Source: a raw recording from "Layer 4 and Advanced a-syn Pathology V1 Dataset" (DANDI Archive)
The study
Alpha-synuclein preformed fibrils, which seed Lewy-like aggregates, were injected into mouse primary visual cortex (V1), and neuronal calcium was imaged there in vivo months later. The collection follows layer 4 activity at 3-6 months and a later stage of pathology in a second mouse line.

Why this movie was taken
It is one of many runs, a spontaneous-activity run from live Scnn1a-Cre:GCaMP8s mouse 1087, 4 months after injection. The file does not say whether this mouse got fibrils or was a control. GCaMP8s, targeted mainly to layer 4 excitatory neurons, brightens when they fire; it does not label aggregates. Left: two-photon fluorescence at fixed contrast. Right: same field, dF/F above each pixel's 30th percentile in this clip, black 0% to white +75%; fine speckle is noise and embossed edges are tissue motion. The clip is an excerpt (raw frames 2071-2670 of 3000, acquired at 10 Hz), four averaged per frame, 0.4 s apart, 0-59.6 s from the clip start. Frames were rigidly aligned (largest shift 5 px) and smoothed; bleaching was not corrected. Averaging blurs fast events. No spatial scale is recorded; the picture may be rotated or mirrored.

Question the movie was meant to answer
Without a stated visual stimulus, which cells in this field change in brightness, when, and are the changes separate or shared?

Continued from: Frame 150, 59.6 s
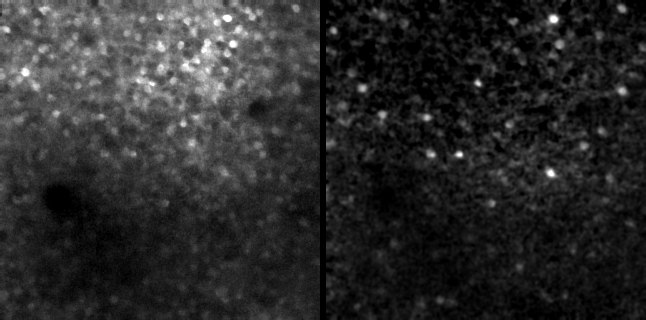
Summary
Layer 4 excitatory neurons receive thalamic input and excite one another while inhibition restrains them, so ongoing activity can recruit a few cells at a time. GCaMP8s reports the calcium that enters as they spike. For the first 46 s, small, changing sets took turns, with a median of three somata clearly above their surroundings at once. Staggered bouts ran from 0.8 to 6.8 s, a sparse-half neuron switched on with a brief field rise at 8.4 s, and one dense-zone neuron stayed active from about 13 to 23.6 s. A cluster formed at 24.4 s, and a lull followed until about 30.8 s. About a dozen cells peaked together at 36.0 s, with a few regrouping at 39.6 and 42.4 s. From 47.2 s recruitment widened to about ten somata, and from 51.6 s to the end to about twenty, with a maximum of thirty. The tissue was displaced from 50.0 s, most at 51.6 to 53.6 s, and did not fully return, so altered focus contributed to this late increase. Throughout, the neuropil rose and fell by 10 to 30% across dense and sparse tissue. Fibril treatment is unknown, so none of this can be tied to alpha-synuclein.

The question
The movie answers this partly. It shows which somata change: a minority, mostly in the densely labelled zone and its margins, with a few beyond the smaller vessel and in the sparse half. Many onsets and decays are separate: different cells lead at 11.2, 25.2 and 46.0 s, and late bouts mostly last about a second. Yet the changes are not fully independent. Cells co-activate more than expected if their timings are shuffled, and one well-separated pair rises together at 36.0, 42.4 and 47.2 to 50.4 s. Some of this sharing coincides with motion, notably at 36.0 s and after 49.6 s. The late increase is the broadest change, but whether it is a population-level change of state or partly a new focal plane is unresolved. The field-wide neuropil swings are also unresolved: similar ones occur in other spontaneous runs of this dataset, and neither their uniformity nor their speed separates coherent input from an optical change. Spike timing, connections and the source of any common drive remain unknown.

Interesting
1. Bout length differs greatly between neurons: one stayed raised for about 11 s, whereas others flared for under a second. This could reflect differences in input, excitability or sensor level. I am fairly sure of the difference, not the cause. Tracking the same cells across the full run and other sessions, with cell-attached recording, would test it.

2. Two distant neurons repeatedly peak together while most cells between them stay quiet. This suggests selective common drive, thalamic, recurrent or arousal-linked. My confidence is moderate, because one of the joint peaks falls in a moment of motion. Correlations across the full run, visual tuning of both cells and a calcium-independent reference channel would help.

3. Recruitment rises severalfold as the tissue moves near 50 s and stays high. The animal may have moved, changing both cortical state and focus; running shifts the imaging plane in awake mice (PMC7318612). My confidence in the rise is high, in a neuronal cause moderate. Running and pupil records with a structural reference volume would separate the two. Comparing known fibril and control mice, with later aggregate staining of the same cells, would test a link to pathology.

